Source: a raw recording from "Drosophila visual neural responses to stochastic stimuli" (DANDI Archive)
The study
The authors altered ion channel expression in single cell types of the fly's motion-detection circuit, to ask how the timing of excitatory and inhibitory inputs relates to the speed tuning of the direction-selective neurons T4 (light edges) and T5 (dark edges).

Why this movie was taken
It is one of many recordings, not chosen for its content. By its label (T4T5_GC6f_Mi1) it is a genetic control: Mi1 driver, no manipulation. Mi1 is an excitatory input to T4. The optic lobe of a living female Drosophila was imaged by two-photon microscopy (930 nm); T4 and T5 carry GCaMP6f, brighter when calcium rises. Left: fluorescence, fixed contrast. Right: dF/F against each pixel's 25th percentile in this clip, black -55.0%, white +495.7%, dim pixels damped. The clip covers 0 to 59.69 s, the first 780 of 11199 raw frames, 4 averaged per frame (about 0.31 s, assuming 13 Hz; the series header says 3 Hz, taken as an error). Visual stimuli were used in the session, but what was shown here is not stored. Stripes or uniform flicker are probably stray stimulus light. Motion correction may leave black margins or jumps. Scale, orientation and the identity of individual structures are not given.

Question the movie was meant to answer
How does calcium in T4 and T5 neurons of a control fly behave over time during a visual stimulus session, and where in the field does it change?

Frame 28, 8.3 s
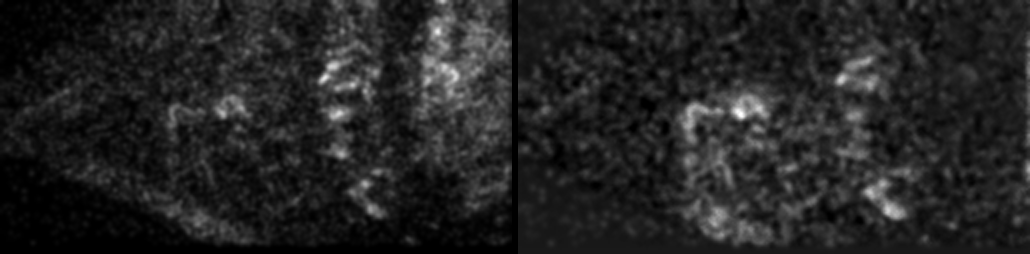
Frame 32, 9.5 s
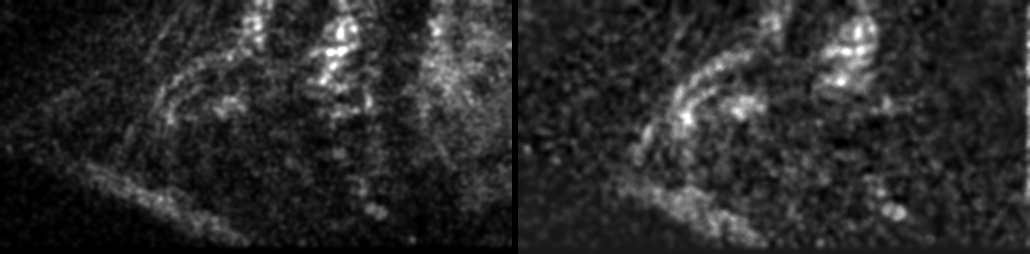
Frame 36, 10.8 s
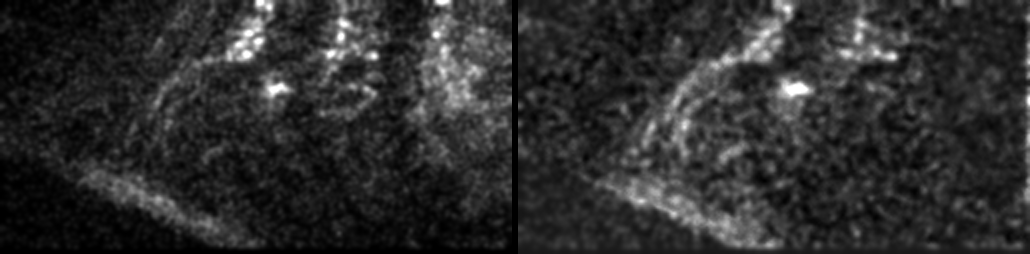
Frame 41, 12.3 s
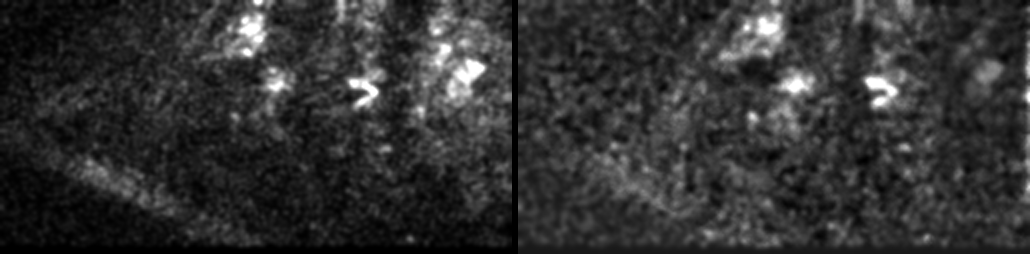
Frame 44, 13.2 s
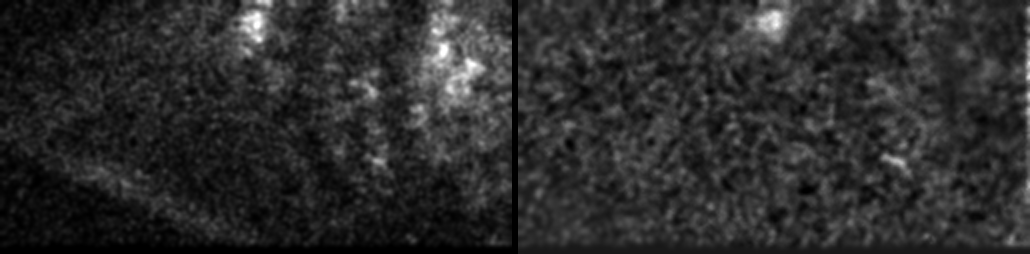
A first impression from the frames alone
Light-edge response repeats after about 48 s, while the intervening response reorders two functional groups. Seen in frames: at 8.3-12.3 s and 56.3-59.7 s the far band column and patch come first, followed by the compact site, the near-column hook and the compact region. At 32.3-33.2 s the compact site is already strong, the near column dominates, the far column is weak and the compact region rises within about a second. The near column, compact site and compact region therefore advance together, as if they formed one group. Inference: two direction or position channels are swapped between alternating stimulus versions. Each version occurs only once or twice here, so the grouping is provisional.

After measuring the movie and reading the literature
Light edges evoke two different response sequences
In one fly's motion-detecting neurons, the first and third of three screen brightenings (48 s apart) evoked nearly the same moving calcium pattern while the second evoked a quicker, partly different one, most simply because differently moving light edges were shown, although the stimulus record needed to prove this is missing.

The stimulus log that would settle this finding is not available, and the middle response was seen only once. Within those limits, the repeat is real and the proposed swap of two groups is not.

Each T4 and T5 subtype prefers one cardinal direction and ends in its own lobula plate layer, in retinotopic neuropils. A moving edge should therefore light up these cells in a travelling sequence, and another edge in another sequence.

Stray light shows the screen brightening from about 8, 32 and 56 s, in a 24-s light/dark cycle also present in all five other flies opened. The first and third brightenings evoke closely similar activity (0.84); the middle one differs (0.45; difference CI 0.31-0.48). In the middle one the compact site and compact region come about 2 s earlier and the near column 0.8 s earlier, while the upper left far column is about a quarter as strong.

The grouping fails. The right far column, supposedly weak, is nearly as strong and 3 s earlier at mid height. Of 106 tissue tiles, 64 advance by over 0.3 s against both other epochs and 9 are delayed. The advance rises with usual latency, also when tested without regression to the mean (0.26 to 1.33 s). A two-component fit is somewhat better than one, but it separates a 10% delayed minority, not the reader's groups. Latency order alone separates the versions poorly (tile rho 0.67 and 0.70). One strip does reverse its order, and a second sweep follows at 33.5-36 s. The lower-left band keeps its sweep direction, so a plain reversal does not fit.

The 48-s pairing is clear in one of five other flies (15982880), holds at fixed delay in another (15983291), is not shown in two, and is contradicted in one, where second and third epochs match (15982547). A dark-epoch test is weakly favourable here and unfavourable in three others. A fixed 48-s loop is therefore not established; shuffled edge order would fit too.

Averaging to 0.31 s and motion correction cannot produce shifts of seconds, but the excerpt cuts off the third epoch. The source paper could not be opened. Another laboratory opens T4/T5 recordings with ON and OFF edges in four directions. The best reading, differently directed light edges driving ordinary T4 responses, is inference; state or gaze change in the single middle epoch remains possible at about 20%.

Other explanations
1. Same edge each time, changed state, gaze or gain in L2: for, only one L2, and 3 of 5 other movies do not show the pairing (one opposes it); against, L1-L3 0.84 and the same pairing at the same times in 15982880. About 20%.
2. Different speed or start position, same direction: for, compressed latencies and same-way band sweep; against, similar L1 and L2 stray-light ramps, and order reversal in one strip. About 15%.
3. Two direction or position channels exchanging rank: for, a 10% delayed minority; against, 64 advanced and 9 delayed tiles of 106, graded advance, and the far column's parts behaving oppositely. About 8%.
4. Artefact of display, drift or averaging: about 2%. Four-frame averaging limits timing to 0.31 s but cannot make 1.9-3.0 s shifts or a 0.84/0.45 contrast. dF/F scaling was not used for these numbers (left panel, stray light subtracted). Shifts have sd 0.7 and 1.4 px; no duplicate frames. Excerpting matters: the clip ends inside L3, truncating late latencies, and leaves just three light epochs of a much longer recording.

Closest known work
PMC5582866 (passages opened), nearest: four T4 and T5 subtypes, one lobula plate layer per cardinal direction, direction selectivity about 0.8 with gratings and with ON/OFF edges. Same principle; no site-by-site latency sequence in the passages read. 
PMC13211874 (passages opened): T4/T5 recordings always start with ON and OFF edges in four directions, 20 deg/s, for ROI selection. Same kind of opening stimulus; another laboratory. 
PMC5047565 (passages opened): different directions activate different regions of T4/T5 terminals; gratings, GCaMP5. 
Left as new: only the description of this fly's sequences; no new principle.

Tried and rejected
Pure speed-up of L1: rejected, one strip reverses and 9 of 106 tiles are delayed. Plain reversal: rejected, band keeps its direction. Fixed 48-s loop in all flies: not upheld. Dark-epoch test: weak in the main movie, against in three others. Free-lag matching removed most of the contrast in 15983291. L2-L3 latency agreement is low (tile rho 0.37) while L1-L2 (0.67) is close to L1-L3 (0.70), so latency ORDER alone hardly separates the two versions; the space-time pattern does. L3 band fit (r -0.30) spoilt by one bad leftmost value. Checks ended in script errors and were rerun.

